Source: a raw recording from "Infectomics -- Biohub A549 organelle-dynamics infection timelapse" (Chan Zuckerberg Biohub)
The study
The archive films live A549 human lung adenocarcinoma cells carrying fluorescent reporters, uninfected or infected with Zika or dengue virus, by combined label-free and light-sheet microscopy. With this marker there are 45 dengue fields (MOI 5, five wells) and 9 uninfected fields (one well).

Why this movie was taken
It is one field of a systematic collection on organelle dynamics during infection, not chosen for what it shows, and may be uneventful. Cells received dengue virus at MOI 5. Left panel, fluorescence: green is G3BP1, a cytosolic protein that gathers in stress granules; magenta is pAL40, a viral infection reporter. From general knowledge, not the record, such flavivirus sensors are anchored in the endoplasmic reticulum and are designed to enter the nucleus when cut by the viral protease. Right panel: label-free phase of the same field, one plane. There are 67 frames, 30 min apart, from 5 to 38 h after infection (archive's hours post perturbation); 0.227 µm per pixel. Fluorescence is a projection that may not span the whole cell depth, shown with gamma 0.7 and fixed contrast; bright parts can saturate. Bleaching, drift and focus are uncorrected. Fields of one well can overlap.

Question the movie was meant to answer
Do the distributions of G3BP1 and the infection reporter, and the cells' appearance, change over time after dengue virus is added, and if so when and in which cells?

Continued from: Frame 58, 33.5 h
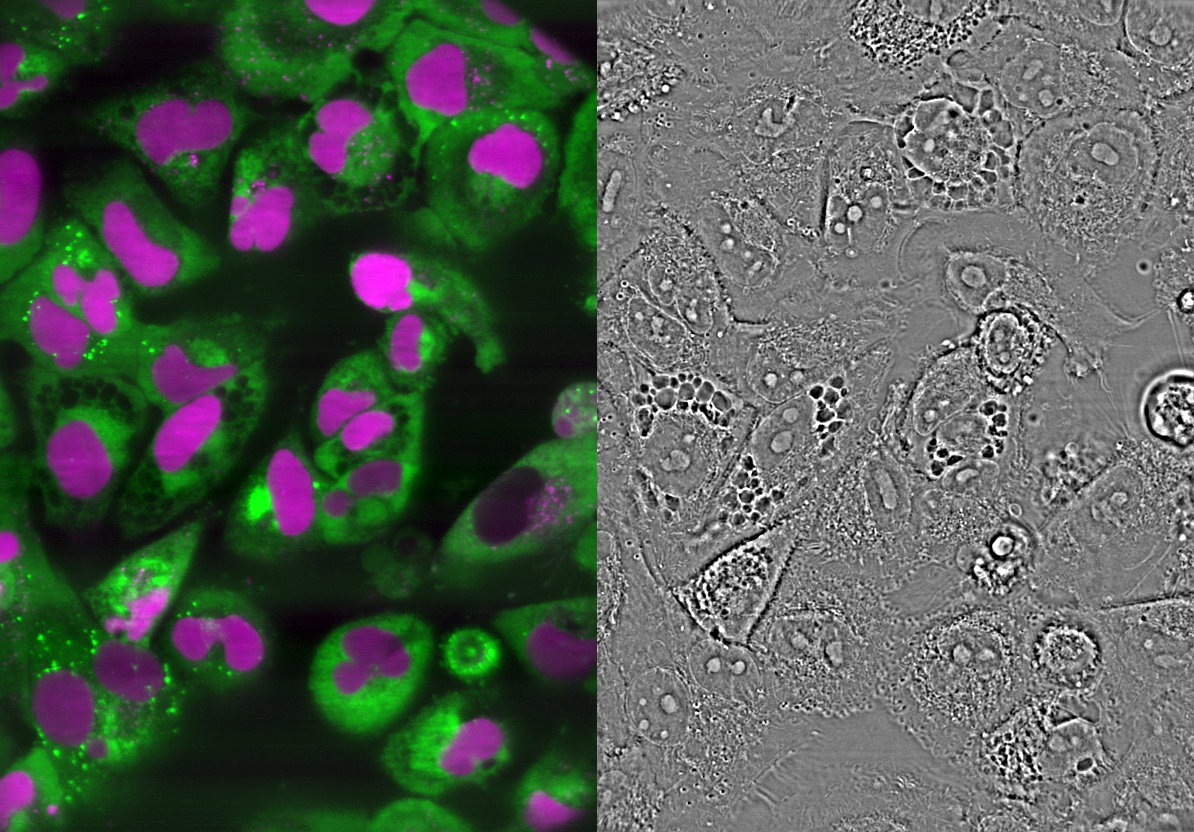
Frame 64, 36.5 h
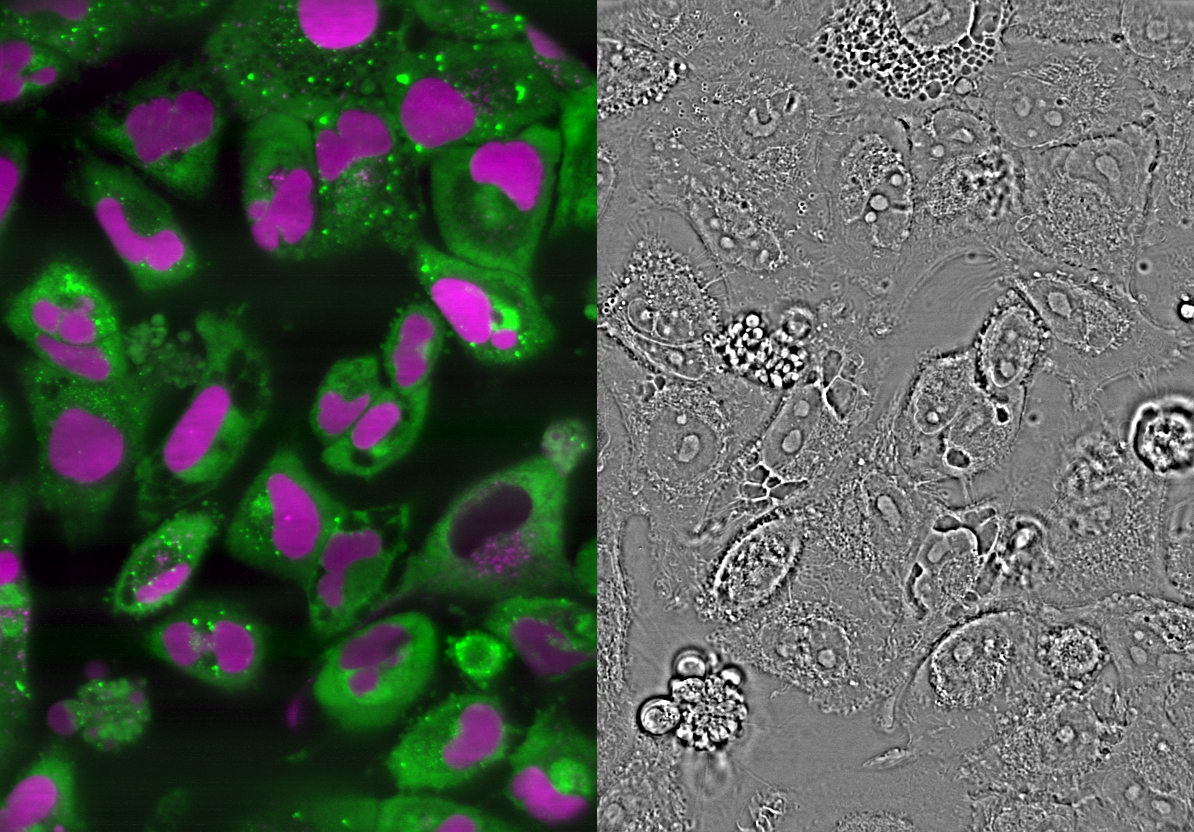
Cells now die abruptly without passing through visible vacuolation, while many vacuolated neighbours recover. The G3BP1-patched cell above the elongated-nucleus cell is attached at 34.0 h and a mass of blebs by 34.5 h. Its pAL40 remains in compact nuclear fragments until 35.5 h and is gone by 36.0 h, fitting apoptosis followed by leakage. The two nuclei of the lower-left pair are replaced together by one blebbing mass at 36.5 h, so they may have shared one cell. Their G3BP1 foci had thinned beforehand, as in the first blebbing cell, but the link is unproven.

Vacuoles largely regress in the large round-nucleus cell, the stacked pair and the upper lobed-nucleus cell; the lower droplet-rich cell gains a ring at 34.0 h and loses most of it by 36.5 h, while the paler-nucleus cell below the stack gains new ones. At 36.0 h bright G3BP1 bodies appear together in the upper lobed-nucleus cell and its upper-right neighbour, absent 30 min before in that neighbour, so adjoining cells can condense in step. The recovered cell's juxtanuclear body instead disperses into small foci between 35.0 and 35.5 h, favouring dynamic granules over a solid aggresome. The pAL40-poor cell stays attached, free of obvious foci and vacuoles.

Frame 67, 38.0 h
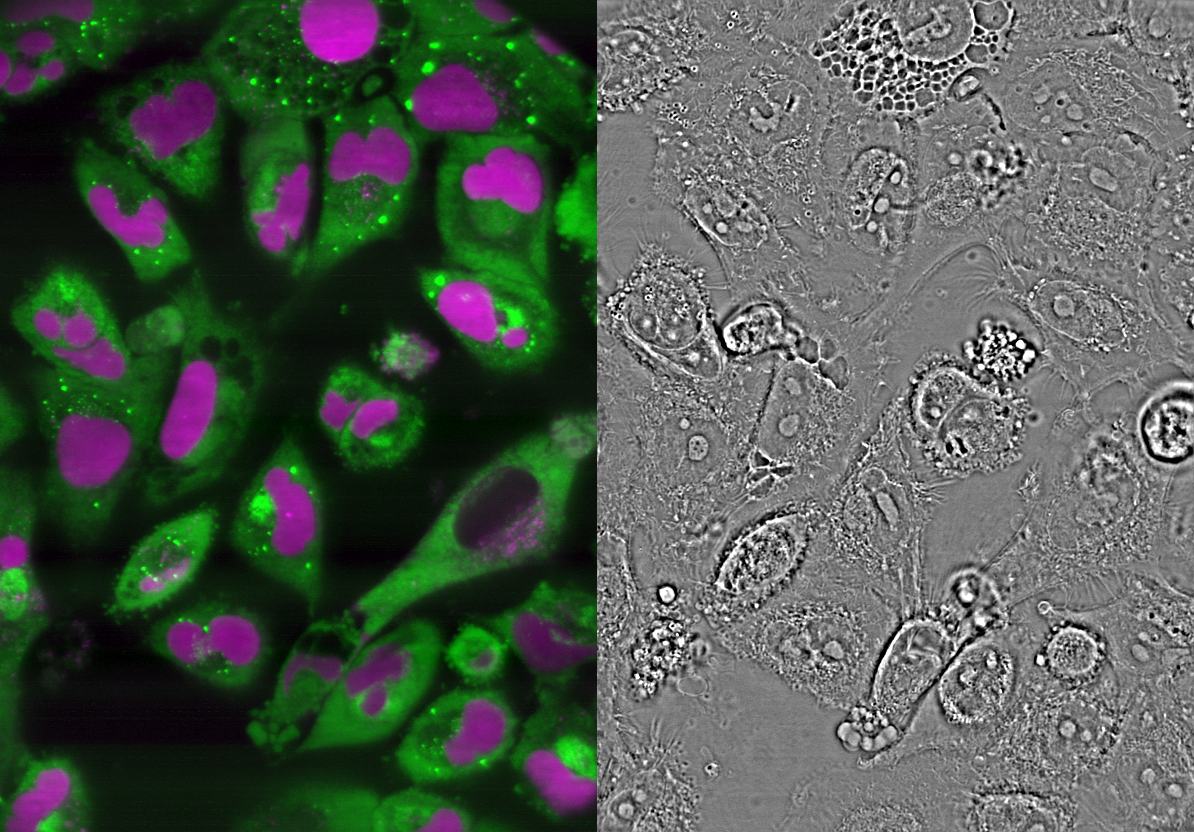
By the last frame, infected cells are still dying one at a time while others rebuild granules. The clearest case is the recovered cell: its juxtanuclear G3BP1 body, dispersed at 35.5 h, regrows from 36.5 h and nearly doubles in peak brightness by 38.0 h beside the same nucleus. That is a repeat cycle, as in the dengue-related hepatitis C virus, where eIF2α phosphorylation and GADD34 make granules oscillate in interferon-treated cells (PMC4996823); whether the same switch acts here is not shown. G3BP1 bodies stay large in the upper-right cells and multiply in the upper-left elongated cell and around the large round nucleus.

The small elongated-nucleus cell above the stacked pair is attached and without large vacuoles at 36.5 h, then a blebbing mass by 37.0 h, its pAL40 spread through the remnant, probably another apoptosis-like death. The lower-left corpse loses nearly all reporter by 37.5 h, consistent with membrane leakage.

The stacked pair shrinks its remaining vacuoles. The paler-nucleus cell below swells one huge compartment by 37.0 h, then is displaced, ending dim in both reporters with blebs at one end, so its recovery is doubtful.

The pAL40-poor cell extends a long process into the vacated space, still with diffuse G3BP1 and a dark nucleus: it stays motile beside dying neighbours, probably uninfected or resisting infection, though reporter failure is possible.

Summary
A549 cells first accumulate the infection reporter in their nuclei, then some remodel G3BP1, and later some vacuolate or die. At 5.0 h pAL40 lies outside dark nuclei and G3BP1 is diffuse. Nuclear haze appears by 8.5 h; pAL40 fills almost every nucleus by 13.0 h and keeps rising in tracked cells to 16.0 h, probably because viral protease frees the sensor from the ER. Cells still divide until about 27.5 h; their daughters' nuclei refill with pAL40 within about an hour, and mitotic cells show no clear granules.

Two cells have G3BP1 puncta at 13.0–14.0 h; convincing condensation begins at 17.0–17.5 h. It moves between scattered foci and juxtanuclear patches, reverses, and recurs in individual cells; it is mostly unsynchronised, but adjoining cells sometimes condense together (26.5 and 36.0 h). This fits dynamic stress granules, perhaps driven by PKR, which the movie does not report. In other dengue-infected A549 cells, PKR-dependent eIF2α phosphorylation appears after 12 h and peaks at 24 h (PMC10653888). Vacuoles appear from 21.5–22.0 h and often regress; one cell collapses just after its vacuoles clear. Abrupt blebbing deaths begin at 28.5 h and continue to 37.0 h. Many attached cells still have pAL40-filled nuclei at 38.0 h.

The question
Yes, all three features change. pAL40 moves into nuclei between about 8.5 and 13.0 h in nearly all cells (compare 5.0 and 16.0 h); G3BP1 condenses from about 17 h in a growing number of cells (23.0, 27.0 and 38.0 h); vacuolation and death follow from about 22 and 28.5 h in individual cells. In the two uninfected fields compared, nuclei stay dark, G3BP1 foci do not increase, and neither large vacuole rings nor blebbing deaths are seen in the frames sampled; a second dengue well shows filled nuclei, rising foci and dying cells. Dengue is therefore the likely cause of all three, though the uninfected fields share one well. Nuclear pAL40 does not predict which cells form granules or die, as similarly filled neighbours differ. There is no viral protein label or independent granule marker, so condensates as true stress granules remain probable rather than shown.

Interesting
1. Large G3BP1-free vacuoles ring several nuclei and often disappear within hours (29.0–36.5 h). They could be reversibly swollen ER or endosomes rather than committed death. Reversal is well supported; compartment identity is not. ER-lumen and endosomal markers, with ion-channel or PIKfyve perturbation, would test this.

2. G3BP1 condensates come and go in the same cell: one cell's foci at 18.0 h clear by 19.5 h and return at 25.0 h, and another's juxtanuclear body forms by 32.0 h, disperses at 35.5 h and regrows by 38.0 h. Stress signalling could be switching on and off, as in hepatitis C infection (PMC4996823). Recurrence is clear in the second cell and less so in the first, where two cells overlap; the mechanism is a guess. Imaging a translation reporter and TIA1 alongside G3BP1, with and without PKR or GADD34, would test it; centrosome labelling would show why the bodies lie beside the nucleus.

3. One cell keeps a pAL40-poor nucleus from 18.0 to 38.0 h, without obvious granules, vacuoles or death, and stays motile. It could be uninfected, resistant or carrying a faulty sensor. One cell gives weak evidence; staining it afterwards for viral RNA, NS3 and interferon-induced proteins would help, as would a functional test of its sensor.

